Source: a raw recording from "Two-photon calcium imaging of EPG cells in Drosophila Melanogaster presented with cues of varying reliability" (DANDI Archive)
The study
The authors image EPG neurons, the head-direction (compass) cells of the Drosophila central complex, to ask how the reliability of cues shapes the head-direction signal and how cues are combined and learned.

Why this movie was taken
It is one of many recordings, not selected for its content. A head-fixed adult female (fly 63, 60D05/GCaMP7f) walks on a ball while a bright stripe rotates around her in open loop, independent of her turns. Stripe speed, direction and position are not in the file. EPG axons are imaged in the protocerebral bridge, which runs across the frame; each half maps the full circle of directions. GCaMP7f brightens with calcium. Top: fluorescence, mean of 12 planes. Bottom: same view, rise above each pixel's 20th percentile in the clip; leftover brain movement also shows there. The 138 frames span 0 to 29.88 s (two volumes averaged, about 0.22 s per frame), with in-plane motion correction, smoothing and fixed contrast. The view is rotated and may be mirrored; scale not recorded. Cumulative ball heading: 0° at 0 s, 169° at 5 s, 22° at 12 s, 169° at 17 s, -5° at 24 s, 62° at 27 s.

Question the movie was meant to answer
How does EPG activity across the bridge behave over time while the stripe moves independently of the fly's turns?

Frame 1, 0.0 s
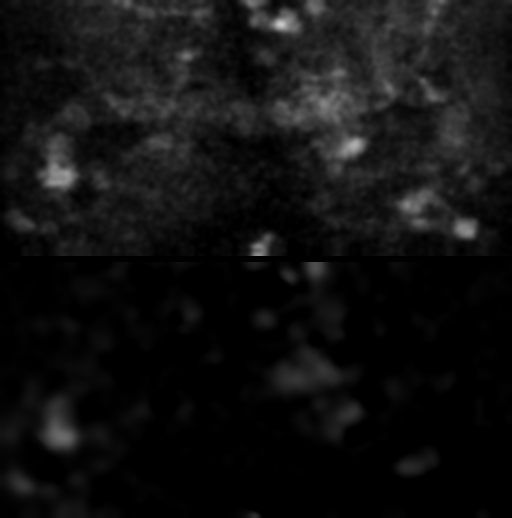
EPG neurons are the fly's compass. Each takes input in one wedge of the ellipsoid body and sends its axon to one glomerulus of the protocerebral bridge. From other work, recurrent excitation (partly through PEN neurons) and broad inhibition (including Δ7 and ring neurons) confine activity to one bump on the ring. Because each bridge half repeats the full circle, that bump should appear as two peaks about eight glomeruli apart, shifting in the same direction along the bridge. Ring neurons deliver visual cues and PEN neurons carry turning signals. Normally the two agree, but here the stripe moves regardless of the fly's turns, so the movie tests whether the bump follows the stripe, self-motion or a compromise.

At the start, the compass probably holds a single heading. GCaMP7f reports raised calcium at the outer end of one half of the bridge and close to the midline in the other half, while most of the arch between them stays dim. That spacing is what one heading represented twice would produce. The compact bright spots off the arch are more likely cell bodies or neurites than bridge glomeruli, and their signal may include brain movement. One frame cannot show which cue set this heading.

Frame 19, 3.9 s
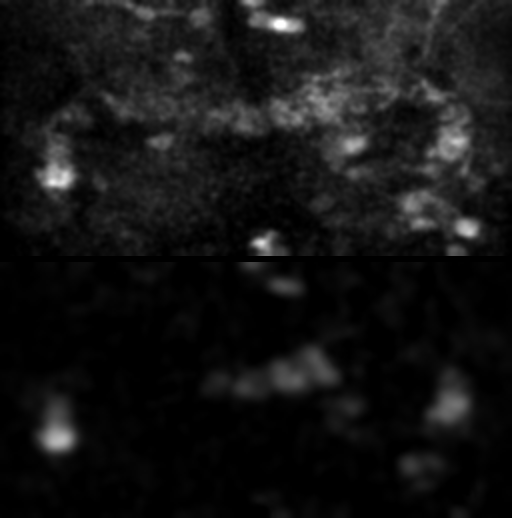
The compass bump first weakens, then strengthens and broadens, apparently across the point where the bridge's map of directions wraps around. By 1.3 s, GCaMP7f signal has fallen in both original patches, the outer end of one half and the inner glomeruli of the other. Both then recover together, as linked copies of one heading should. From 2.6 s, EPG axons at the opposite outer end also light up, and the central patch extends across the midline.

Three active zones need not mean two headings: since the outer end of each half continues onto the inner end of the other, a bump straddling that seam would appear at both outer ends and around the midline. The new activity suggests a shift of about one glomerulus, but the first peak persists and brightens, so broadening explains more than clean travel.

The fly turns throughout, but bump strength does not simply follow turning: the ball turns 44° in the first second as the signal weakens, and 50° from 1 to 3 s as it recovers. A 94° turn by 3 s has moved the bump far less. Without the stripe's position, neither cue can be credited.

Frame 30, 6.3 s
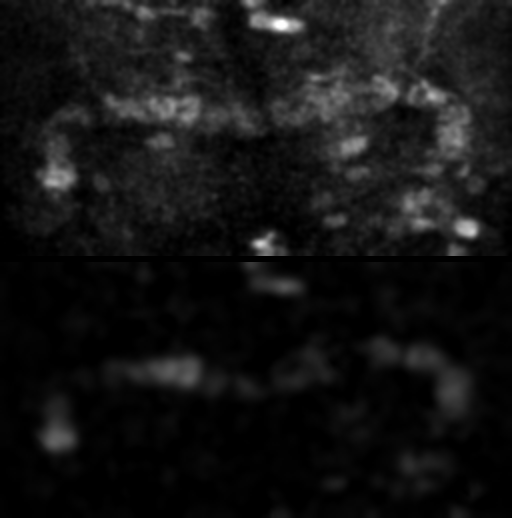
The compass bump now leaves the seam and rotates along the ring map. Until about 5.2 s, EPG activity stays at both outer ends and around the midline. From then, calcium spreads from the innermost glomeruli of one half into its middle, while in the other half it spreads from the outer end up the arch toward the midline. Both copies therefore move in the same direction along the bridge, as a single rotating heading should, which supports the seam interpretation.

The old position fades late: by 6.3 s the first outer end and the midline are dimmer but still active. This could be slow GCaMP7f decay, or a new peak growing before the old one is fully inhibited. The bump is broad and comparatively weak during the shift.

The fly reverses its turn as the bump leaves: the ball climbs to 169° at 5 s, then falls to 129° at 6 s. PEN neurons driven by that reversal could push the bump; alternatively, ring-neuron input is dragging it with the stripe. The bump had already crept the same way while the ball turned the opposite way, which turning alone would not produce.

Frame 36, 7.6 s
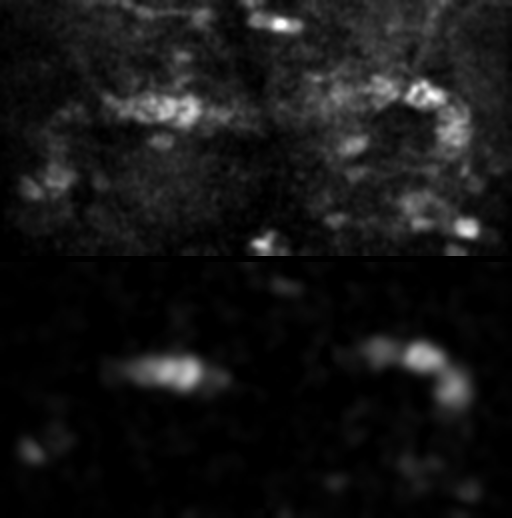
The compass now settles on its new heading: the bump stops travelling and sharpens nearly in place. EPG axons at the old outer end lose most of their calcium signal by about 6.8 s, and activity around the midline dwindles to faint flickers. Meanwhile the middle of that half and the outer bend of the other brighten steadily, leaving two strong, matched peaks. This again fits one heading represented twice.

Broad inhibition, probably through Δ7 and ring neurons, would suppress the losing directions while recurrent excitation strengthens the winner. GCaMP7f decay may also contribute to the fading, so the order does not prove competition. At the outer bend, the glomerulus nearer the midline becomes strongest, but the other half shows no matching shift, so this is better read as reshaping than further rotation.

A small signal beside the dimmed outer end appears around 6.8 s; it may be a neurite or brain movement, not a second heading.

The fly is still turning, with the ball going from 129° at 6 s to 96° at 7 s, so the nearly stationary bump is not simply integrating turns. It is not closely following the stripe either, if the stripe kept a steady speed, which is not recorded.

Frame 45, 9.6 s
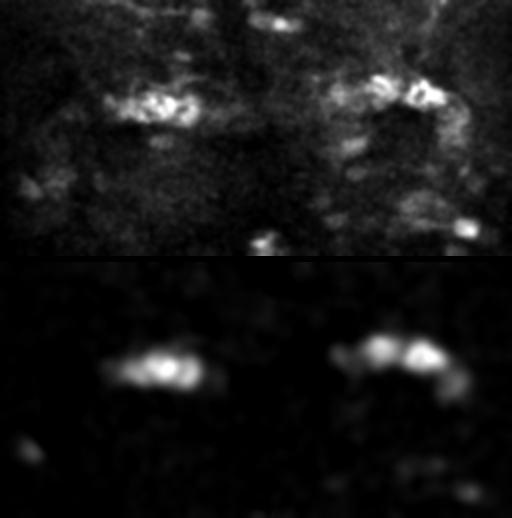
The compass bump resumes rotating, but slowly, and strengthens as it goes. In the half with the outer bend, EPG axons in the bend lose calcium while the next glomerulus toward the midline brightens, mostly by 8.7 s; the glomerulus between them stays strongest. A fainter signal then appears one step farther inward. In the other half, the peak shifts away from the midline, so both copies again move the same way along the bridge, continuing the earlier rotation. This makes the reshaping noted at 7.6 s more likely the start of this drift.

The bump advances by rebalancing activity among neighbouring glomeruli, probably less than one glomerulus overall, and nearly stops after about 8.9 s. Slight PEN asymmetry during a gentle turn could nudge it, as could a slowly moving stripe. The stronger peaks suggest greater net excitation or more synchronous EPG firing, but do not reveal which cue is responsible.

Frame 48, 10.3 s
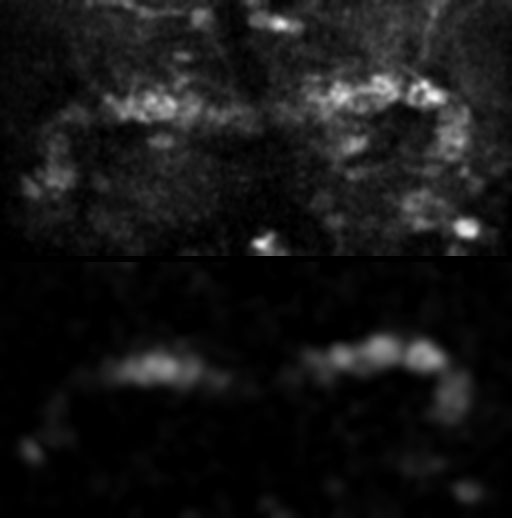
The compass bump loses strength and focus: EPG activity spreads to neighbouring directions while both peaks weaken. GCaMP7f signal falls in both halves within about 0.7 s, most clearly in the half that held a single compact patch. In the other half, calcium recruits glomeruli toward the midline, while the bend itself dims and the outermost edge beyond it brightens. Faint activity extends to both sides of the compact patch too, so the two copies widen together.

The gain on the midline side of one half, and a slight outward bias in the other, fit continued slow rotation, but broadening dominates. Off-bridge spots stay about as bright, arguing against a simple loss of focus.

Weaker recurrent drive together with less effective broad inhibition could flatten the bump; conflicting stripe and turning inputs might cause this. The ball still turned 27° between 9 and 10 s, so the fly had not stopped just before. Slow calcium decay during a new shift could also smear the bump. A flatter bump may mark less certain heading, but no behaviour here tests that.

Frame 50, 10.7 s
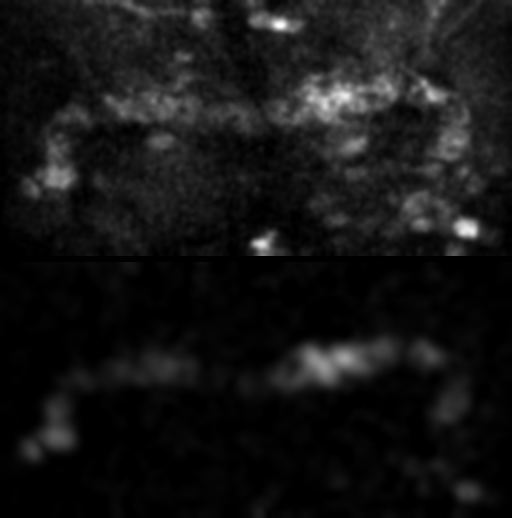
The compass bump is rotating quickly again, with new activity building ahead of the old peak as the old one fades. In the half with the outer bend, the strongest EPG activity passes from the outer arch to glomeruli nearer the midline, stepwise through 10.5 s. In the other half, the middle patch dims while calcium rises at the outer end, so both copies move the same way as before. The broadening at 10.3 s now looks largely like the start of this shift, rather than mainly a loss of focus.

Residual activity behind the peaks probably combines slow GCaMP7f decay with incomplete inhibition. The unequal copies may reflect glomerular differences or a bump still in transit.

The bump is now approaching its starting position, so it has gone most of the way around the ring. From 5 to 10 s it moved about 155° while the ball turned steadily through 126°, which turn integration could nearly explain. Its further advance of roughly 110° in the last 0.7 s would need a very fast turn, hinting at a stripe contribution, but imperfect turn-to-bump scaling or an unsampled turn could also explain it.

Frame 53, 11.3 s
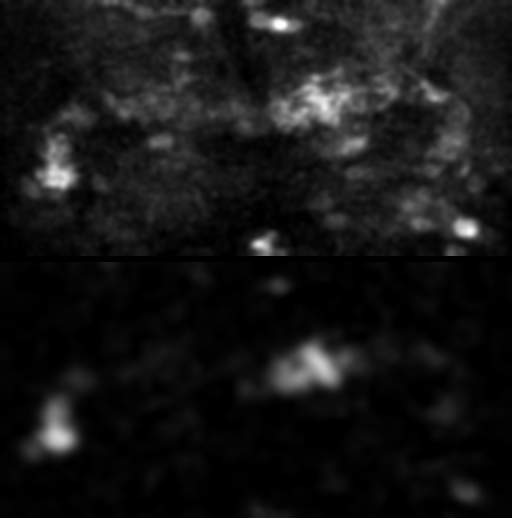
The compass bump completes its fast shift and re-forms as a narrow, strong peak close to its starting heading. EPG axons near the midline and at the opposite outer end gain calcium together, while the trailing arch of one half and the middle of the other go nearly dark. The peak advances less than one glomerulus, mostly by 11.1 s; after that, sharpening dominates.

The two copies are now better matched, so their inequality at 10.7 s was probably mostly a bump in transit. Old activity faded in about half a second, consistent with GCaMP7f decay plus inhibition (probably Δ7 and ring neurons), while recurrent excitation would strengthen the winner.

The turns do not match this journey. From 10 to 11 s the ball goes from 43° to 61°, slightly reversing its turn, while the bump sweeps forward through roughly a third of the ring. Earlier, a net 169° turn by 5 s accompanied a bump advance of only about 60°. Turn integration alone fits poorly; stripe input is a plausible, unproven contributor.

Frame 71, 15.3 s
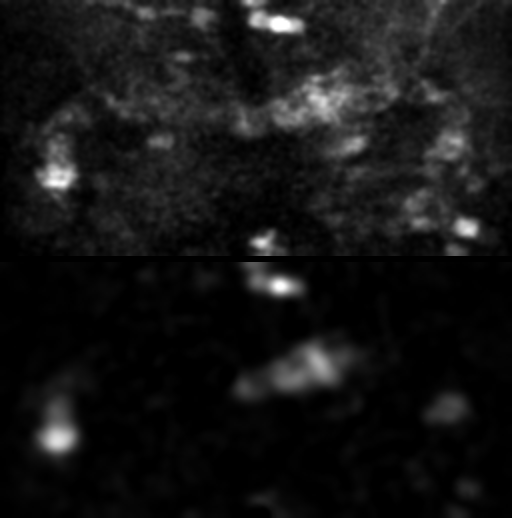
The compass bump mostly holds its heading, then begins to widen across the map's seam. EPG axons at the first outer end keep high calcium, increasingly confined to the outermost glomeruli. The matching peak beside the midline stays put, dimming until about 14.4 s and then partly recovering. From about 13.3 s its activity reaches across the midline, and by 14.6 s the opposite outer end rises too. These are the next positions in the direction the bump has been rotating, much like the pattern at 3.9 s. By 15.3 s the glomerulus on the trailing side of the midline peak brightens as well, so the bump is widening both ways rather than cleanly shifting.

An off-bridge spot brightens steadily until about 14.6 s while the bump stays. It may be an EPG cell body or neurite accumulating calcium during sustained firing, though a brain shift in depth could also do this.

The ball turns from 22° at 12 s to 106° at 15 s, the same way as during the earlier seam hold, while the bump advances less than half a glomerulus. Self-motion therefore moves the bump weakly here, perhaps because stripe input opposes it.

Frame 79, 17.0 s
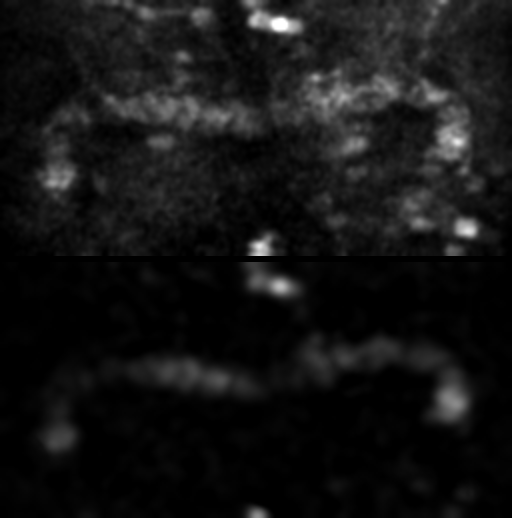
The compass bump holds near the seam for about another second, then abruptly gives way to a fast, diffuse shift. Through 16.4 s, EPG axons at the first outer end and beside the midline stay active. The spread to the trailing glomerulus away from the midline peaks at about 16.1 s and fades, so the partial shift noted at 15.3 s had stalled. By 16.8 s both old peaks weaken and low calcium spans nearly the whole bridge. By 17.0 s activity has built from the innermost glomeruli into the middle of one half, and at the outer bend of the other, continuing the earlier direction of rotation.

The arch inward of the bend brightens too, so slow GCaMP7f decay cannot explain all the breadth; inhibition is probably not yet confining the new bump. Rapid motion within averaged volumes could add blur.

The fly's turn is slowing as the bump leaves: the ball reads 106° at 15 s, 151° at 16 s and 169° at 17 s. No net sharp turn triggers the exit, so stripe input finally overcoming recurrent excitation is the better candidate, although a brief back-and-forth turn would be missed.

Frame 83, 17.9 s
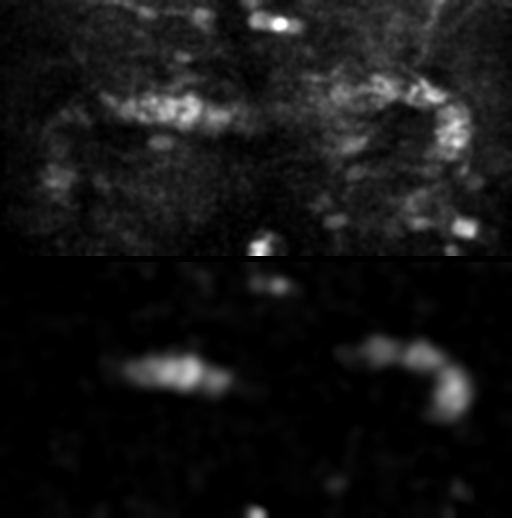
The compass bump finishes leaving the seam and consolidates at a new heading, mainly by suppressing old activity and strengthening what was already rising. EPG axons around the midline lose most of their calcium by 17.4 s and the old outer end by 17.7 s. Meanwhile the middle of one half and the outer bend of the other brighten together. The peak edges away from the midline in the first half, and the arch inward of the bend gains in the other, so slow rotation continues. Inhibition is probably confining the bump again, although it still spans several glomeruli.

The off-bridge spot that brightened during the seam heading now fades gradually, favouring an EPG cell body or neurite tuned to it.

The old outer end went dark in the same way about 10.6 s ago, and the new peaks rose about 11 s after their previous rise. The bump made a full circle between these exits, while the ball, 129° at 6 s and 169° at 17 s, turned little overall and back and forth. That suggests repeated stripe input, though two passes cannot prove it.

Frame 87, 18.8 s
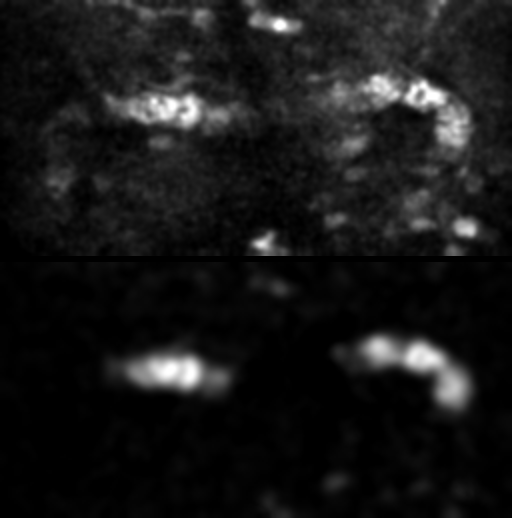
The compass bump keeps rotating slowly in the same direction while gaining strength, again by rebalancing activity among neighbouring glomeruli. In the half with the outer bend, EPG axons nearer the midline gain calcium from 17.9 s, and the next glomerulus inward overtakes the bend by about 18.5 s. The bend changes less, losing signal mainly at its outer edge. In the other half, the middle patch brightens and extends slightly away from the midline while its inner edge fades, so both copies move together, probably by less than one glomerulus.

Stronger peaks with little activity elsewhere suggest that recurrent excitation and broad inhibition now support a well-formed bump, although several glomeruli remain active. GCaMP7f rise and decay times may smooth the shift.

This resembles the strengthening drift near 9 s, but follows seam exit sooner. A repeated stripe path could explain the similarity, with self-motion or changing stripe speed altering the timing; neither is resolved here.

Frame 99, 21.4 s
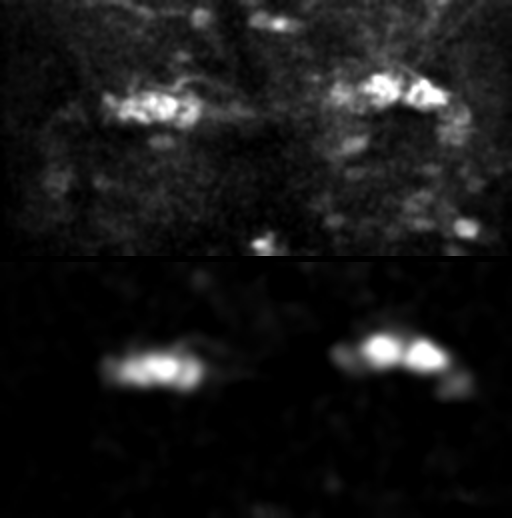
The compass bump keeps creeping the same way around the ring, first sharpening and then reaching ahead. In the half with the outer bend, EPG axons in the bend lose calcium steadily over about 2.5 s while the two arch glomeruli toward the midline strengthen. This decline is far slower than the half-second fading seen at 11.3 s, so EPG firing in the bend is probably falling gradually, rather than just leaving slow GCaMP7f decay. In the other half, the inner edge goes quiet by about 20.5 s and the peak edges outward, so the copies stay linked.

The faint signal inward of the arch disappears by 19.6 s, then returns at 21.4 s as the other half gains at its outer edge. Inhibition probably confined the bump before its leading side was recruited again.

Similar recruitment preceded the fast shift near 10.5 s, but one late change cannot show that another is beginning. Slow stripe motion or gentle turning could drive the drift.

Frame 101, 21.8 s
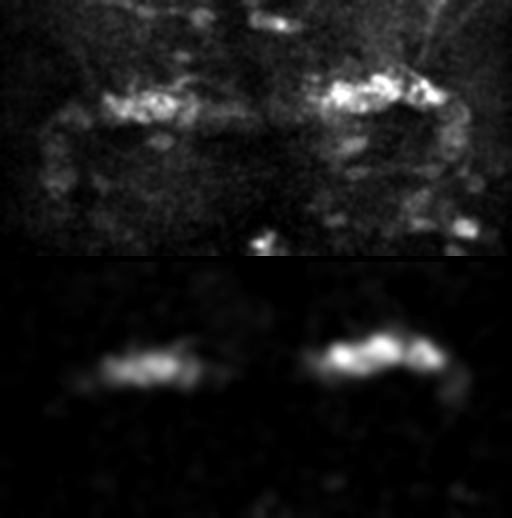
The compass bump speeds up from a creep into a faster shift, so the leading-side recruitment at 21.4 s was the start of this move. In the half with the outer bend, EPG axons inward of the arch go from weak to nearly the strongest within about 0.4 s, and faint calcium appears still closer to the midline. The outer arch glomerulus and the bend dim mostly between 21.6 and 21.8 s. In the other half, the patch weakens, most clearly at its inner edge, while faint signal appears beyond its outer edge, so both copies still move together.

New activity rises before the old peak is lost, so the bump broadens and one copy weakens. Slow GCaMP7f decay and inhibition lagging behind new excitation probably both contribute.

A similar shift began about 11.5 s ago, near the 11 s interval between seam exits, which favours recurring stripe input. The ball's turns also roughly repeat every 12 s, so periodic turning could contribute, but the ball read 38° at both 20 s and 21 s... the fly's 66° to 38° drift since 19 s is gentle and gives no sign of a sharp turn driving this move.

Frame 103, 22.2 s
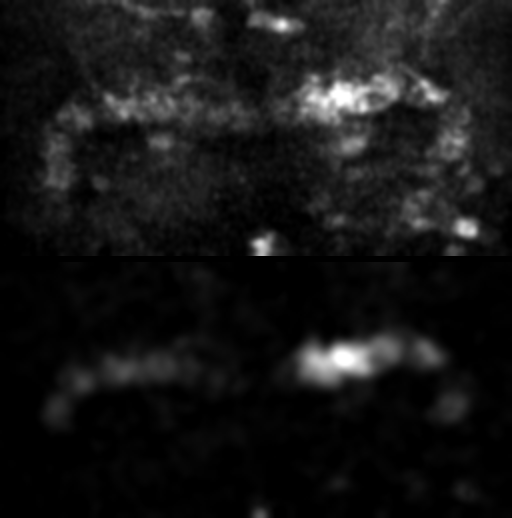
The compass bump continues its fast shift, and EPG activity is again handed forward faster than it is cleared behind. In the half with the outer bend, the glomeruli closest to the midline gain calcium at both steps, the neighbour just outside them becomes the clear peak, and the outer arch and bend lose about half their signal. In the other half, the middle patch dims while weak activity spreads to the outer end, so both copies still move the same way.

That second copy is now much weaker and more diffuse, as at 10.7 s. Falling activity at the old position before the new one builds could explain this, as could glomerular differences; the recurrence makes a position-dependent effect plausible. Faint calcium also rises beyond the outer bend, as it did during the shift at 10.3 s, so brain movement is an unlikely cause. Across the seam, this lies ahead of the bump, so it may be early leading-edge recruitment or incomplete inhibition.

The ball reads 38° at both 21 and 22 s, no net turn while the bump starts and carries through most of this shift. That favours the stripe over self-motion, unless a quick back-and-forth turn fell between samples.

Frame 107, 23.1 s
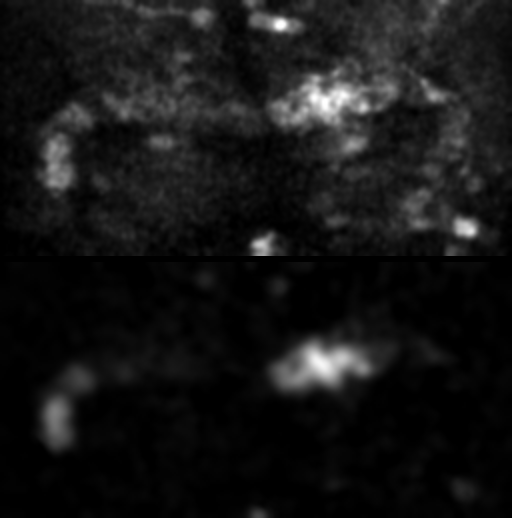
The compass bump now completes this fast shift, returning to within about one glomerulus of its starting heading for the second time. EPG axons at the outer end of one half brighten, mostly by 22.9 s, as that half's middle goes quiet. In the other half, the strongest activity passes inward by 22.7 s and the glomerulus beside the midline keeps gaining calcium, while the outer arch fades. The linked copies thus arrive together, with inhibition and GCaMP7f decay probably clearing the old position. The bump stays broad beside the midline and weaker at the outer end, so consolidation is less complete than at 11.3 s.

The faint signal beyond the outer bend disappears as the bump approaches, arguing against the leading-edge recruitment suggested at 22.2 s.

The bump has made nearly two circuits in one direction, whereas the ball, 0° at the start and 11° at 23 s, turned back and forth with almost no net turn. Self-motion integration alone explains this poorly; rotating stripe input probably dominates, although stripe position remains unknown.

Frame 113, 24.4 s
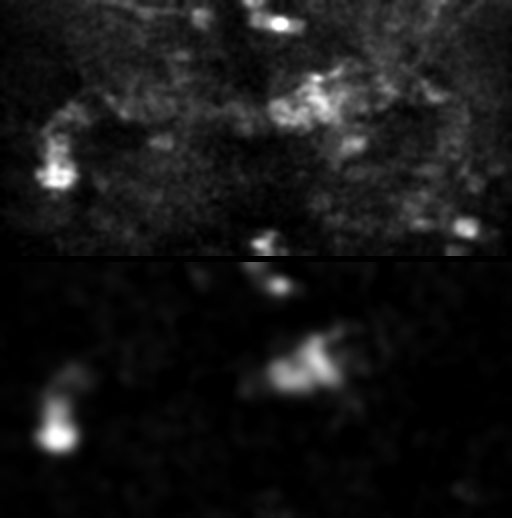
The compass bump consolidates near its starting heading and creeps slightly farther the same way, partly by clearing its trailing side. In the half active beside the midline, the glomerulus farthest from the midline loses nearly half its calcium by 23.8 s and about three quarters by 24.4 s. This is slower than the earlier half-second fading, so its firing is probably declining gradually as inhibition returns, with GCaMP7f decay adding to it. In the other half, EPG activity concentrates at the outermost tip, which strengthens mostly after 23.6 s while the arch behind it stays faint. The copies are therefore still linked, though the tip now outshines the midline peak. That imbalance also developed near 15.3 s, suggesting a position-dependent glomerular difference.

An off-bridge spot near the midline brightens steadily after the bump arrives. It is the one that rose and faded with this heading before, so its return supports an EPG cell body or neurite tuned to it, more than chance brain movement.

Faint signal just across the midline by 24.4 s may begin another spread over the seam, but is too weak to be sure.

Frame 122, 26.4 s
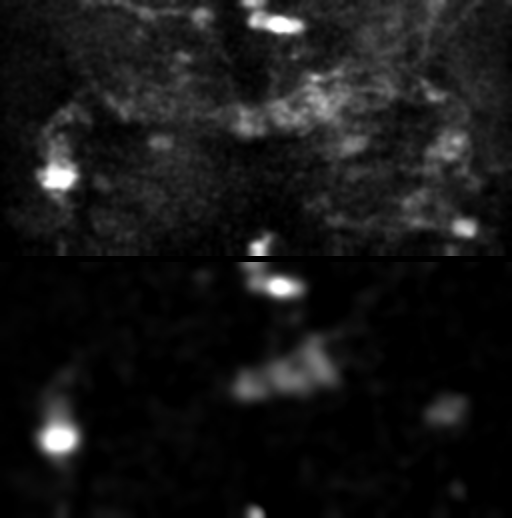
The compass bump is again spreading slowly across the map's seam, confirming the start suspected at 24.4 s. EPG axons just across the midline gain calcium steadily, while the original patch beside the midline dims gradually. The opposite outer end joins only at 26.2 s and strengthens by 26.4 s. The first outer end stays intense at its tip as the arch behind it fades, so activity is being recruited ahead before the old peak gives way.

The second outer end lags its midline partner by over a second, as it did before 15.3 s. Linked copies should rise together. A fixed glomerular difference in axon number or labelling could explain a lag, but at the first pass, near 2.6 s, the two rose together, so drive to the copies may also vary. The off-bridge spot brightens again, strengthening the tuned EPG cell body or neurite reading.

Both steps recur about 11.4 s after the last pass, close to the interval between seam exits, favouring periodic stripe input. The ball also turns from -5° at 24 s to 46° at 26 s, the same way as in both earlier seam holds, so the fly's turns recur with the bump and self-motion may contribute.

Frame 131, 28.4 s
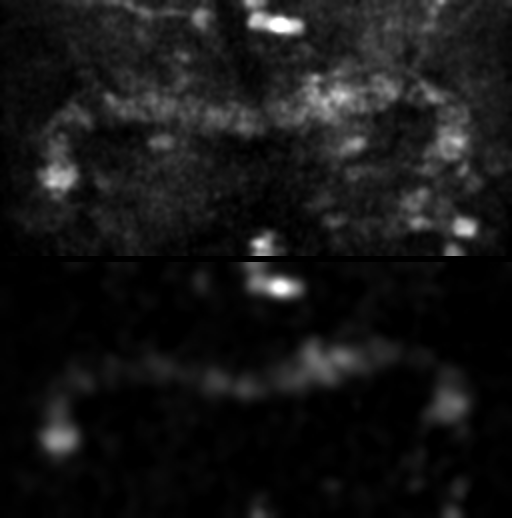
The compass bump stalls at the seam, then loses confinement. From 26.6 to 27.5 s, EPG activity beside the midline spreads outward within its own half, and the arch behind the first outer tip regains faint calcium. Both are trailing positions, so the bump broadens backward, against its usual rotation. Meanwhile the tip dims steadily over about 2 s, slower than the half-second fading seen earlier, so its firing is probably declining gradually.

From 27.9 s activity also reaches outward from the innermost glomeruli across the midline, and by 28.4 s weak calcium spans nearly the whole bridge. Off-bridge spots stay bright, arguing against focus loss. Weakened excitation and less effective inhibition could flatten the bump, perhaps as stripe and turning signals conflict; the ball turned 67° between 24 and 27 s.

A similar diffuse state preceded the fast shift at 16.8 s, again about 11.6 s ago, fitting periodic stripe input. No new peak has formed yet, so a third exit is only likely.

